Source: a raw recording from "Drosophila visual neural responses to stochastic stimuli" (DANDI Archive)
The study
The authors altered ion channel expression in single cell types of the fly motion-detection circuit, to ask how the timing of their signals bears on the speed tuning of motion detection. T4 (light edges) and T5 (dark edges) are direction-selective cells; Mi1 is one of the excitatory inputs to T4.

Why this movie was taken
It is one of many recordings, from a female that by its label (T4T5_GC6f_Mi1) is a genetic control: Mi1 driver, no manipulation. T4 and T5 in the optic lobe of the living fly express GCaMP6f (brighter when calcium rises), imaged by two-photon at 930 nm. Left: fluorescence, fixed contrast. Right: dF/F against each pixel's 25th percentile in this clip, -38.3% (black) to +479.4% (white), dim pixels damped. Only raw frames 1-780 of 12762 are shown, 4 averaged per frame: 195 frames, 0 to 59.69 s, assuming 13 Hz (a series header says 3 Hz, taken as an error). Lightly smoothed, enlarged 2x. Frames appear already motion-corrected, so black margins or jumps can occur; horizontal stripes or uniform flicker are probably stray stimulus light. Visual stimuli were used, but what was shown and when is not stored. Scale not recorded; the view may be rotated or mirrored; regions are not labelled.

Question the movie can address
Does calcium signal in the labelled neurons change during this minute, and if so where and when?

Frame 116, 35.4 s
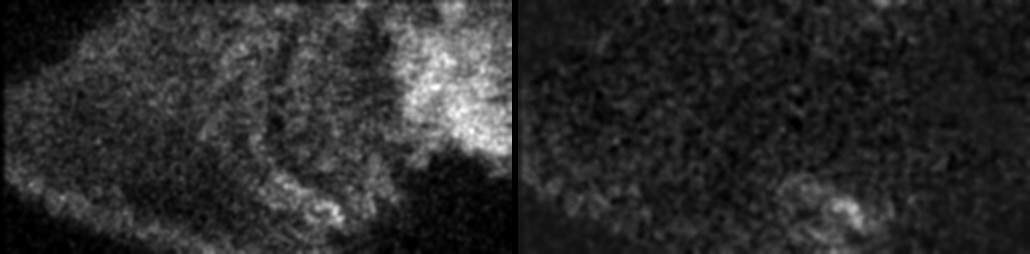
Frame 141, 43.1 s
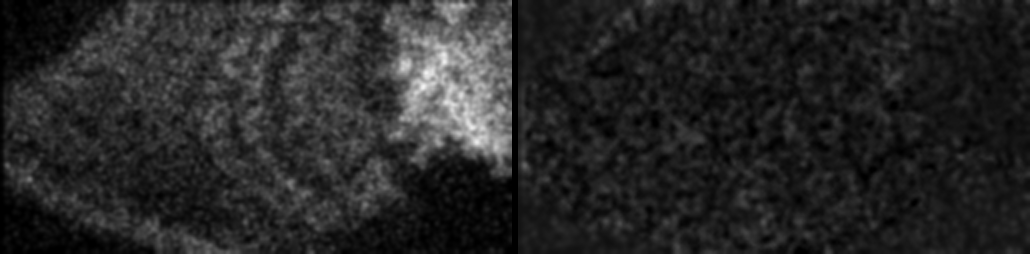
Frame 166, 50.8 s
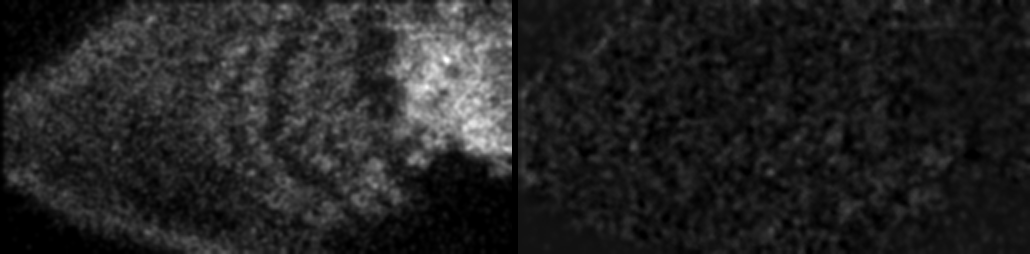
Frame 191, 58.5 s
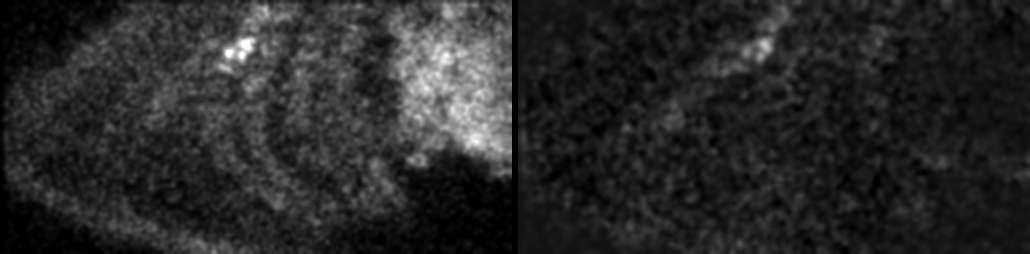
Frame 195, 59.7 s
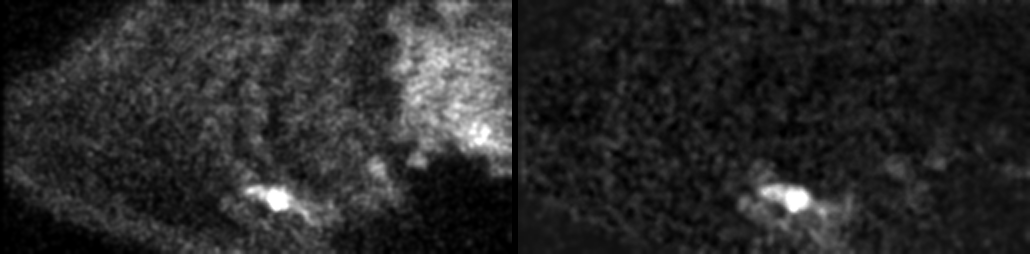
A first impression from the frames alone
The third burst repeats the terminal sequence, but the lower border stays dark. At 9.5-10.2 s the lower border is clearly raised along with the upper terminals, and at 11.1-11.7 s its outer corner brightens strongly. About 48 s later the upper and then lower terminals respond strongly again (58.5 and 59.7 s), yet neither fluorescence nor the dF/F map shows an obvious border or corner response. The notes interpret this strip as dendrites feeding the active terminals, so the dissociation is unexplained. Possibilities: slow depth drift took the active dendrites out of the plane, dendritic responses adapted, or the third burst was carried by the other cell type (T4 versus T5) ending in the same layer.

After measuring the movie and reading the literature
Same nerve endings fire, their border barely does
In one fly's motion-sensing cells, nerve endings that had lit up with a strip at the tissue edge lit up again 48 seconds later in a similar pattern but with about a fifth of the edge signal; a second fly shows a similar loss at the same clock time, partly confounded by movement, and the cause is untested.

T4 and T5 cells gather signals on dendrites in the medulla or lobula and send them to terminals in the layered lobula plate. Here the layered arcs are probably terminals and the lower strip one dendritic field; neither is labelled. The first reader noticed that the third burst repeats the terminal sequence of the first while the strip stays dark.

First, what could not be tested: the stimulus is not stored, T4 and T5 cannot be separated, and the clip ends before the phase at which the strip was brightest in burst 1 (frames 40-43).

What is seen is one event in one fly. Terminal maps of burst 3 match those of burst 1 at r 0.69-0.87. The strip is weak but not dark: over eight matched frames its rise is 0.20 of burst 1, against 0.77 for the upper outer and 0.77-1.13 for the lower outer terminals. The repeat is not exact, however. The upper inner terminals fall to 0.36-0.46 and an axon bundle to about 0.15. Averaging, smoothing and display scaling cannot produce so local a loss; the excerpt does hide the later wave.

Focus loss between bursts 2 and 3 is unlikely, because resting texture matches to the noise ceiling and burst 2 lit the strip strongly. The tissue did settle a little before burst 1. Simple adaptation fits poorly, since the strip was brighter in burst 2.

Of five other movies, one was usable. In rec_15983302 terminal maps of frames 194-195 match those of 38-39 (r 0.73-0.76), and the border is at 0% where burst 1 gave 29-62%. But that image shifted by 4.6-6.2 px at frames 38-40, so only frame 37, at 32%, is nearly free of movement. Its inner terminals also do not clearly fall (0.75-0.99), so the layer difference in the main fly did not repeat. This is support, not proof.

Activity keeps about the same clock in several flies, so burst 3 is most likely a different epoch of a stimulus series that drives many of these terminals but few dendrites in the plane, or reaches them later (about 50%). T5 cells (15%), a true separation of dendritic and terminal calcium (14%), movement or depth (13%) and truncation alone (8%) remain. Against the favoured reading, the early stray-light rise is similar in bursts 1 and 3 in the main fly.

The source paper could not be opened. The nearest paper opened, PMC5047565, shows direction-dependent terminal layers; what is left as new is only the comparison of strip and terminals. The contrast is real in this fly, and its cause is unknown and probably ordinary.

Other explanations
1. T5 cells ending in the same layer carried burst 3: about 15%. FOR: same layer and place without this border. AGAINST: stray light rises in burst 3 whereas T5 prefers darkening (established knowledge); the upper-left border, which rises about 40% in the darkening phases, is -3 to -20% in burst 3. In rec_15983302 the top-left structure reached 96% in one darkening phase but only 9% in the other, so it is an unreliable marker.
2. Same stimulus, dendritic calcium depressed or gated while terminals respond (compartment dissociation): about 14%. FOR: close terminal maps; inner terminals preserved in rec_15983302. AGAINST: border larger in burst 2 than in burst 1's early window; the main fly's axon bundle and inner terminals also fall.
3. Movement or small depth change between bursts 1 and 3: about 13%. FOR: settling before burst 1 in both flies, and a 4.6-6.2 px shift during burst 1 in rec_15983302. AGAINST: in the main fly texture is stable between bursts 2 and 3 and burst 2 lit the border.
4. Truncation or delay as sole cause: about 8%. The early border wave's matched window is inside the clip and is reduced.

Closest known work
Nearest opened: PMC5047565 (opened in passages), two-photon calcium imaging of T4/T5 axon terminals in the lobula plate; motion direction decides which sublayer is active. Same: terminal activation depends on the stimulus. Differs: gratings, terminals only in the passages read. Left as new: a border-versus-terminal comparison across stimulus epochs, in one main event and one confounded repeat.
PMC13211874 (opened in passages): T4/T5 recordings always began with ON and OFF edges in four directions for ROI selection. Same: the kind of opening series inferred here. Differs: another laboratory, terminal ROIs.
PMC6797552 (opened in passages): second optic chiasm anatomy; T4 axons join medulla to lobula plate, T5 join lobula to lobula plate. Supports two separate dendritic fields; no activity data in the passages read.
PMC8371135 (opened in passages): direction selectivity arises in T4/T5 dendrites; T5 dendrites imaged in the lobula. No dendrite-terminal comparison across epochs in the passages read.

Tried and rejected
Withdrawn from my first draft: that inner-band terminals fall by half in both flies. A check shows it only in the main fly. Also narrowed: the second fly as decisive, because its burst 1 contains a 4.6-6.2 px shift.
Adaptation as sole cause: border larger in burst 2. Drift between bursts 2 and 3: texture at ceiling. Stray light as the source of the border signal: subtracted, difference stays. First border ROI in rec_15983302 missed the strip; replaced, and checked with a wider strip and unregistered frames, both still near zero in burst 3. Sliding-baseline chance estimate discarded: its baselines overlap the decay of bursts.

